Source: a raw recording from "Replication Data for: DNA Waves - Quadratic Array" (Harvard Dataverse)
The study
Cell-free polymer biophysics. Purified, fluorescently stained DNA is pushed by pressure through a square micropillar array. The collection varies DNA length, concentration, buffer and pressure; four recordings split emission by polarisation. Nothing is alive.

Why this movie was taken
It is a polarisation recording of phage lambda DNA (48.5 kbp), 400 ng/uL in 5x TE with beta-mercaptoethanol (inferred 3%), at the start of the array (inferred from file name). Pressure goes 25 to 200 to 500 to 1000 mbar (unit inferred); change times and flow direction are not recorded. Widefield, 4x. Grey is DNA-bound dye (YOYO-1), roughly local DNA amount and illumination; pillars (about 18 µm pitch) and walls are dark. Left and right halves are the same field in two polarisations (which is which is unknown); their difference reports DNA orientation. The channel lies diagonally. About 5.33 µm/pixel (inferred); 561 frames, 105.2 ms apart, 0 to 58.94 s. Time-bin averaging blurs fast motion; fluid can pass several pillars between frames; noise can rise from 55 s. Single molecules are not resolved. Contrast is fixed within this movie.

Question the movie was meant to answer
How are DNA amount and orientation distributed at the start of the array, and do they change as driving pressure is raised?

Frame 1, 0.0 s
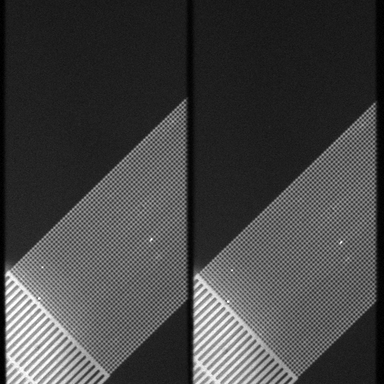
The system is a crowded solution of phage lambda DNA, stained with YOYO-1, that pressure pushes between fixed pillars. At rest, each 48.5 kbp molecule is a coil about a micrometre across. At 400 ng/µL, about four times the overlap concentration estimated for this DNA in 5x TE [PMC10893274], neighbouring coils interpenetrate, so the solution should be viscoelastic. Flow through the gaps shears and stretches the chains, and thermal motion recoils them. If stretching outpaces relaxation, elastic stress can build up; in other pillar-array studies, concentrated DNA then forms moving waves of uneven concentration and orientation. Because YOYO-1 sits between base pairs with its dipole roughly perpendicular to the helix axis, aligned chains should make the two polarisation images differ. Raising the pressure tests when this happens.

The DNA now fills the array almost evenly, outlining every dark pillar without visible bands or depleted zones. The barred region at the array's end is brighter, probably because it holds more solution per area, though concentrated DNA or uneven illumination could contribute. The two polarisations look closely matched, so no strong local alignment is evident, but weak or uniform alignment cannot be excluded. A few compact bright spots, paired in both images, may be DNA aggregates or stained debris. One frame cannot show flow; pressure is presumably at the initial 25 mbar.

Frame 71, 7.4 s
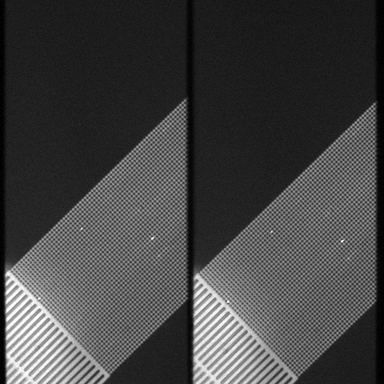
The DNA solution is flowing from the barred region, the upstream side here, into the pillar array. One compact stained particle, probably a DNA aggregate or debris, shows the direction: it travels diagonally along the channel, apparently starting more slowly and then keeping a fairly steady pace. It covers roughly 50 µm/s, about three pillar spacings per second, although a particle that brushes pillars may lag the fluid. A second particle stays at the array's entrance. A third, farther in, shifts by less than a pillar spacing early on and then holds, so both are probably caught on pillars.

Despite this flow, the lambda DNA stays evenly spread, with no bands or depleted zones, and the polarisation images still match closely. The chains are repeatedly deformed in the gaps, but at this presumably lowest pressure they probably recoil or stretch without building coordinated, array-scale waves. Uniform or pore-scale alignment could still go undetected.

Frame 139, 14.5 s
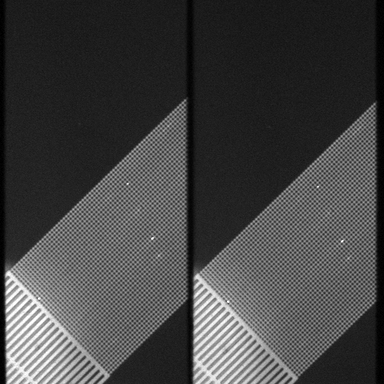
The DNA solution is still in steady flow. The travelling particle keeps a uniform pace of about 50 µm/s straight along the channel, without pausing, weaving or speeding up, so the pressure probably has not been raised yet. The DNA carrying it stays evenly spread, and the two polarisations still match, with no bands or alternating contrast.

At this speed a molecule probably meets a new row of pillars every 0.3-0.4 s. Related studies of lambda DNA at this concentration use a relaxation time of 1.43 s [PMC10893274], so the chains probably do not fully recoil between gaps: relaxation would span about four rows. That is still far from wave-forming conditions, because in arrays of triangular pillars waves appeared only when it spanned roughly 100 rows or more [PMC10603618]. Some lasting stretch is therefore compatible with this calm, even flow.

The particles at the entrance and farther in stay caught. Beside the inner one, a faint streak roughly along the flow also holds its place; it may be snagged DNA drawn out by the current, though flickering brightness makes its shape uncertain.

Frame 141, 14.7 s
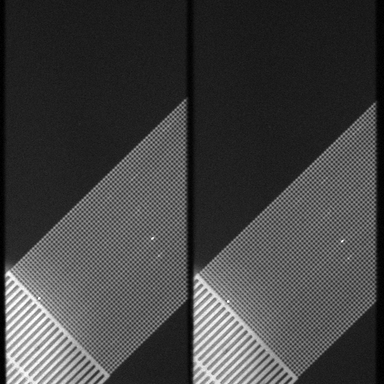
The flow through the array has probably just jumped, as expected if the pressure has been raised from 25 to 200 mbar. The travelling particle, steady at about 50 µm/s until now, suddenly moves about 30 µm and fades to a faint trace by 14.7 s, in both polarisations. At its old pace it would have moved only about 5 µm in that time and stayed sharp. A fast-moving particle is smeared into the background, so its new speed cannot be measured.

The DNA responds in the same moment: brightness across the array falls by about 6% in roughly 0.1 s, and by less in the barred inlet. Bleaching is unlikely, since faster flow brings fresh dye. DNA may be leaving sheltered spots between pillars, or chains may be aligning along the channel; with the polarisers at 45° to the array, alignment along it would dim both images alike.

The particles at the entrance and farther in stay caught, so their pillars still hold them against the extra drag. No bands appear yet, so any waves need more time, or more distance along the array, to develop.

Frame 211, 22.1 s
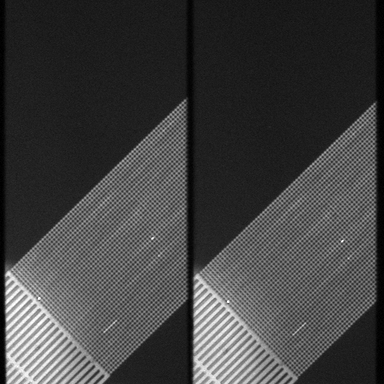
The faster flow has now organised a little of the DNA into faint lanes along the flow, supporting a pressure step near 14.7 s. Lanes sharpen from 15 s, peak near 16.1 s and settle to a weaker level by about 17.5 s, as a start-up response of stretched chains might. Between pillars the DNA signal also becomes more lane-like, probably because DNA thins in the sheltered gaps between successive pillars; such depleted zones are known from these arrays [PMC10893274].

Two patterns then coexist. Several lanes keep their places through 22.1 s, including one just upstream of the caught inner particle, and are probably snagged DNA or DNA held in slow zones. Over them, faint modulations of DNA drift downstream at roughly 0.3-0.4 mm/s, so weak travelling structure is already present, although no broad band forms.

At about 21.7 s a compact particle enters and crosses the first rows as a streak about five to six pillar spacings long. It advances at 0.7-0.9 mm/s, and its length matches its advance between views, so the streak is mostly motion blur. This is more than fifteen times the earlier 50 µm/s, exceeding the eightfold pressure rise, as shear thinning would allow.

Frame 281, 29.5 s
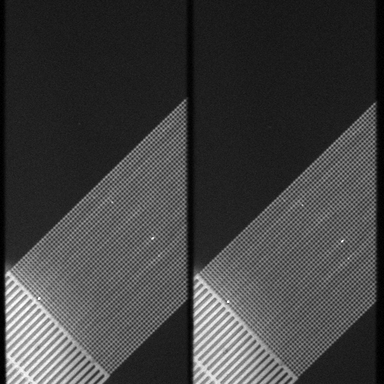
The DNA solution appears to have settled into its faster flow, probably still at 200 mbar, without organising into array-wide bands. The particle in the streak keeps about 0.8 mm/s and leaves the field by 22.9 s. A second streak differs: from about 25.9 to 27.9 s it slides along one side wall at only 0.36 mm/s, yet it is longer than the first. Blur at that speed cannot explain its length, so it is probably a body of DNA drawn out to roughly 0.1 mm. The wall may slow it, so the lower speed is no sign of a pressure change.

A small particle, probably aggregate or debris, is held just inside the entrance beside the opposite wall from 23.3 to 25.8 s. It slips, and a similar spot lodges about 0.5 mm downstream along the same wall by 26.8 s and stays put through 29.5 s. It is probably the same particle caught twice.

The fixed lanes keep their places, as expected for snagged DNA or DNA in slow zones, while weak modulations keep drifting past at about 0.35 mm/s, slower than the first particle. The two polarisations differ only by a small, nearly uniform amount, so no band of reoriented chains has formed.

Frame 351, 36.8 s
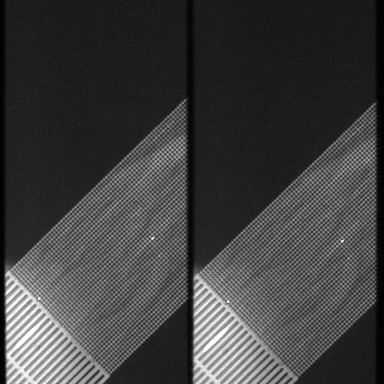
The DNA solution has crossed into a regime where flow organises it into moving waves, probably because pressure stepped to 500 mbar near 29.8 s. There the array dims within about 0.1 s, as at the earlier step, and by 30.3-30.7 s curved, branching denser and sparser bands span many pillar spacings. They travel downstream at roughly 0.4-0.5 mm/s and are rearranged in every later view, unlike the fixed lanes. The strongest, a broad oblique band behind a depleted strip, crosses the far part of the array near 31 s; contrast then falls to a lower, fluctuating level.

Faster flow probably stretches the entangled chains again before they relax, so elastic stress builds and feeds back on the flow. The first broad band carries orientation as well as amount: near 31 s its signal is about 13% above typical in one polarisation but only 2% above in the other. Its chains are therefore turned away from the channel axis, since alignment along the axis would affect both alike. Later bands here show little of this.

A small spot near one wall is gone by 31.9 s, probably dislodged, while the entrance and inner particles hold. An elongated bright mass in the barred inlet at 36.8 s is probably an arriving DNA aggregate.

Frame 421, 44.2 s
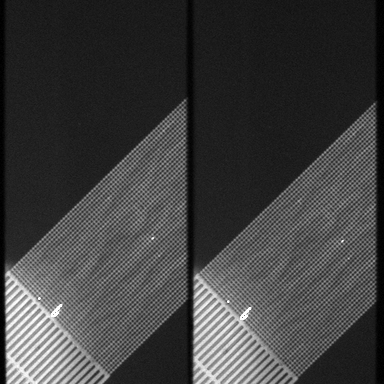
The flow keeps reorganising the DNA into waves, and the entrance pillars have now trapped a large DNA aggregate. The elongated mass crosses the inlet between 36.7 and 36.9 s and lodges across the array's entrance at 37.0 s as a compact, very bright body. Over the next half second the flow draws it into the first pillar rows, where it wraps around several pillars, tapers along the flow and barely moves through 44.2 s. Entanglement or its size probably holds it against the drag. Its longer outline in the inlet was probably partly motion blur.

The waves do not depend on this plug, since they were present before it lodged, and no lasting depleted wake forms behind it. Bands keep being replaced as they move downstream at roughly 0.35-0.4 mm/s, including one across the far part of the array at 40.5 s. By 44.2 s they look fainter and finer, at the low end of the range seen since about 32 s, so this is a fluctuation.

The two polarisations mostly share the pattern. Local differences are small and scattered, so chains in these weaker bands probably turn little from the channel axis, while alignment along it would go undetected.

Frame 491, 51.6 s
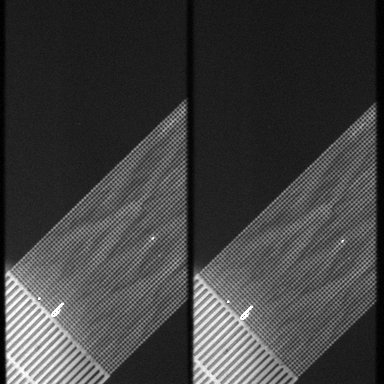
The flow again drives the DNA into stronger, array-scale waves, almost certainly because pressure stepped to 1000 mbar near 44.8 s. Band contrast roughly doubles within a second and stays high to 51.6 s, and the waves now travel at about 0.9 mm/s instead of roughly 0.4. A spontaneous recovery would not explain both. The inferred changes, near 14.7, 29.8 and 44.8 s, are 15 s apart, which suits a timed schedule.

The waves now clearly carry orientation. Dense bands slanting to one side of the channel axis are brighter in one polarisation, and those slanting to the other side in the other, by about 10%. One band at 45.6 s is 16% above typical in one image and 5% in the other. So chains are turned away from the axis in opposite senses in oppositely slanted bands, as when stretched DNA follows flow that is locally deflected left or right.

The bands change course in every view. Contrast is weaker in the first pillar rows, suggesting that chains need repeated stretching through gaps before stress builds into waves. The trapped aggregate has drawn out into a thinner downstream tail, consistent with greater drag on a deformable DNA mass. The entrance and inner particles hold.

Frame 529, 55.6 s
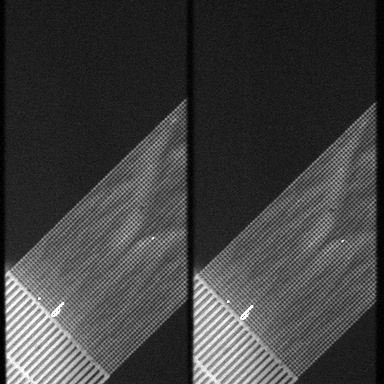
The flow keeps the DNA in strong, restless waves, with no sign of settling at what is probably 1000 mbar. Long lanes at 51.6 s give way to a dense band along one side wall by 52.9 s. By 54.2 s a bright dense streak there borders a depleted pocket, and by 55.6 s a broad dense band slants across the channel with a depleted strip on its downstream side. The slanted bands at 54.9 and 55.6 s look alike but are separate waves: the pattern moves at about 0.9 mm/s, so the first has been carried most of the way out of view.

The fluid outruns the waves. A bright particle, probably aggregated DNA, enters at 54.3 s, covers about 0.6 mm by 54.5 s, or nearly 3 mm/s, then snags and curls before vanishing. Chains must therefore pass through a wave while stress and slowed DNA renew it.

Oppositely slanted bands again favour opposite polarisations: at 53.1 s a band tilted one way is 10% above typical in one image and level in the other, while one tilted the other way shows the reverse. The first pillar rows stay comparatively even, so waves build up downstream. The trapped aggregate and inner particle hold while bands form and vanish around them.

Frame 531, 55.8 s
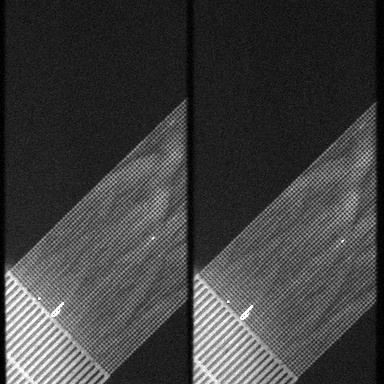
The waves are being carried quickly downstream while the DNA within them rearranges. The upstream end of the dense slanted band stays recognisable at each step, and the pattern advances along the channel by about 11 pillar spacings in about 0.2 s, or roughly 0.9 mm/s. The particle that crossed at nearly 3 mm/s shortly before suggests that the fluid moves faster still, so the waves lag it and the DNA inside a band is continually exchanged.

The band also breaks up and shortens, and a new curved dense band strengthens from one side wall. A second band sweeps past the caught inner particle without displacing it, leaving finer, weaker lanes. Such rapid growth and break-up would suit stretched, entangled DNA storing and releasing elastic stress.

Orientation changes along with amount. At 55.6 s the band reaching the inner particle favours one polarisation by about 10%, while by 55.8 s the steeper dense mass beyond it favours the other by a similar margin, so neighbouring bands hold chains turned opposite ways from the channel axis. The entrance rows remain comparatively even.

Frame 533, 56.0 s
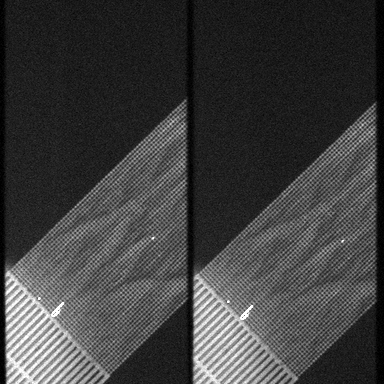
The flow has replaced the wave pattern again within about 0.2 s. The dense mass downstream of the caught inner particle moves toward the far end of the view and elongates by 55.9 s, and is no longer recognisable by 56.0 s. It has probably left the field, since the pattern moves at about 1 mm/s here, though it may have broken up.

Meanwhile, narrow forked bands sharpen in the upstream half, and a dense patch near one side wall becomes a broad band with a sharp, depleted oblique edge. The inlet and first pillar rows remain nearly even, so these bands probably grew within the array rather than being carried in. Contrast now begins closer to the entrance than before, so the build-up distance fluctuates. Elastic stress in repeatedly stretched, entangled chains could drive this growth.

The new broad band is oriented as it forms: it is about 8% above typical in one polarisation and slightly below typical in the other, the sense seen before in bands of this slant. So DNA gathers and turns away from the channel axis together. A dense lane ends at the inner particle, but others form away from it, so it is not needed to start waves.

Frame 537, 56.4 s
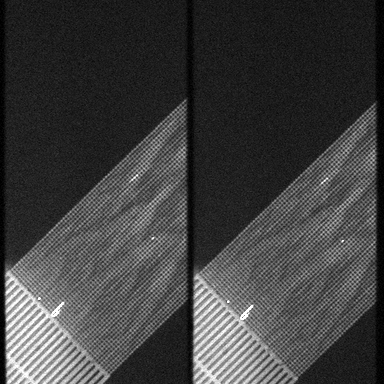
The flow has broken the broad bands into narrower lanes, most of them now running close to the channel axis. The broad band with the sharp depleted edge, near one side wall, stays recognisable for about 0.2 s as its edge shifts downstream, then splits into several lanes by 56.4 s. Its strong preference for one polarisation, clearest at 56.1 s, shrinks to a smaller patch as it splits, as expected if its chains swing back toward the axis, where both polarisations are affected alike. This suits stretched, entangled DNA exchanging elastic stress with the flow, although uneven flow could also shear a band apart.

A compact particle, probably an aggregate, appears near the entrance beside the other wall at 56.2 s and is gone from there by 56.3 s. Streaks then lie farther downstream along the same wall, faint at 56.3 s and bright at 56.4 s. If all are one particle, it averages roughly 3 mm/s, about three times the wave speed. Its sharp outline at 56.2 s suggests it briefly paused on a pillar, but the streaks could be other particles or drawn-out DNA.

The first rows remain comparatively even, and the trapped aggregate and inner particle hold.

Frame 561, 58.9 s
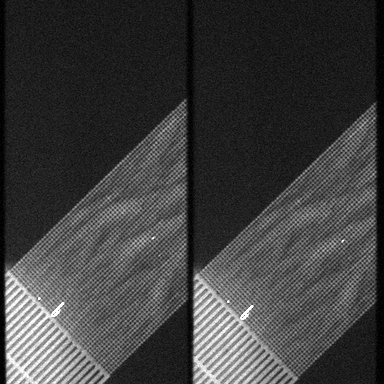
The flow keeps the DNA in waves to the end, without settling or building steadily, at what is probably still 1000 mbar. The bright streak at 56.4 s slows and curls at 56.5 s and is gone by 56.6 s, favouring a passing particle that briefly snagged. Narrow lanes give way to a much more even mid-array by 57.7 s, with a dense curved band left at the far end. Oblique bands return by 58.1 s, and by 58.9 s a curved dense band borders depleted strips. Entangled chains may repeatedly store and release elastic stress, making the waves intermittent. Even in this lull the array as a whole stays more uneven than it was just before 44.8 s, so the change there remains best explained by a pressure step.

Dense lanes again reach the caught inner particle from upstream at 58.1 and 58.9 s, but averaged over these seconds the DNA there is no denser than beside it, so the particle does not clearly steer the waves.

Across the movie, DNA goes from even, to faint fixed lanes with weak drifting modulations, to moving waves strongest beyond the first rows, presumably as pressure rises. The returning bands again favour one polarisation or the other by about 10%, so chain orientation varies with them.

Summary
Pressure drives a crowded solution of lambda DNA between pillars. The gaps stretch the entangled coils and thermal motion recoils them, so the response should depend on whether flow outpaces relaxation. From 0 to 14.6 s the DNA stayed even while a stained particle travelled at about 50 µm/s. Near 14.7 s the particle blurred away and the array dimmed by about 6%, probably because pressure rose. Fixed faint lanes and weak modulations drifting at 0.3-0.4 mm/s followed, while a particle passed at 0.8 mm/s. Near 29.8 s the array dimmed again, and branching dense and depleted bands moved at roughly 0.4-0.5 mm/s. A large aggregate lodged at the entrance at 37.0 s. Near 44.8 s band contrast doubled and wave speed rose to about 0.9 mm/s, while particles passed at nearly 3 mm/s. The waves weakened at 57.7 s, returned by 58.1 s and continued to 58.9 s. Elastic stress is inferred, not measured.

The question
The movie answers most of it. DNA amount starts nearly even, then shows faint lanes, then moving dense and depleted bands, in three sustained steps 15 s apart (14.7, 29.8 and 44.8 s) that fit the three pressure rises, although change times are unrecorded. Contrast is weakest in the first rows. Orientation changes too. The polarisations match at first, the first broad band near 31 s favours one of them, and from 44.8 s dense bands slanting opposite ways favour opposite polarisations by about 10%. The mid-array recording shows the same link in its high-pressure phases and none at its initial low pressure. Which way the chains point stays open, since the halves are unlabelled, and alignment exactly along the channel would dim both alike. The dimming at each step may include such alignment as well as DNA loss. Labelled polarisers and a calibrated ratio are needed.

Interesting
1. Waves strengthen beyond the first pillar rows: after 44.8 s, fluctuations are small for about 10 rows and level off near 35. A related study needed about 50 rows [PMC10893274]. Chains may need repeated stretching before stress builds. I am confident of the pattern, less of the cause. Vary DNA length and pillar spacing, and measure contrast against rows crossed.

2. The entrance aggregate holds and draws out a thinner downstream tail after 44.8 s, so it behaves as a deformable solid. It may be entangled DNA; lambda's cohesive ends can join molecules, which might contribute. The deformation is clear, its composition a guess. Compare heat-treated DNA with filled-in ends, and add DNase or protease.

3. The waves move at about 0.9 mm/s while passing particles reach nearly 3 mm/s (54.3 and 56.3 s). Waves may therefore be places where DNA is briefly held and turned, with fluid running through them. My confidence is moderate, with two particles. Add tracer beads and compare bead and wave speeds at each pressure.

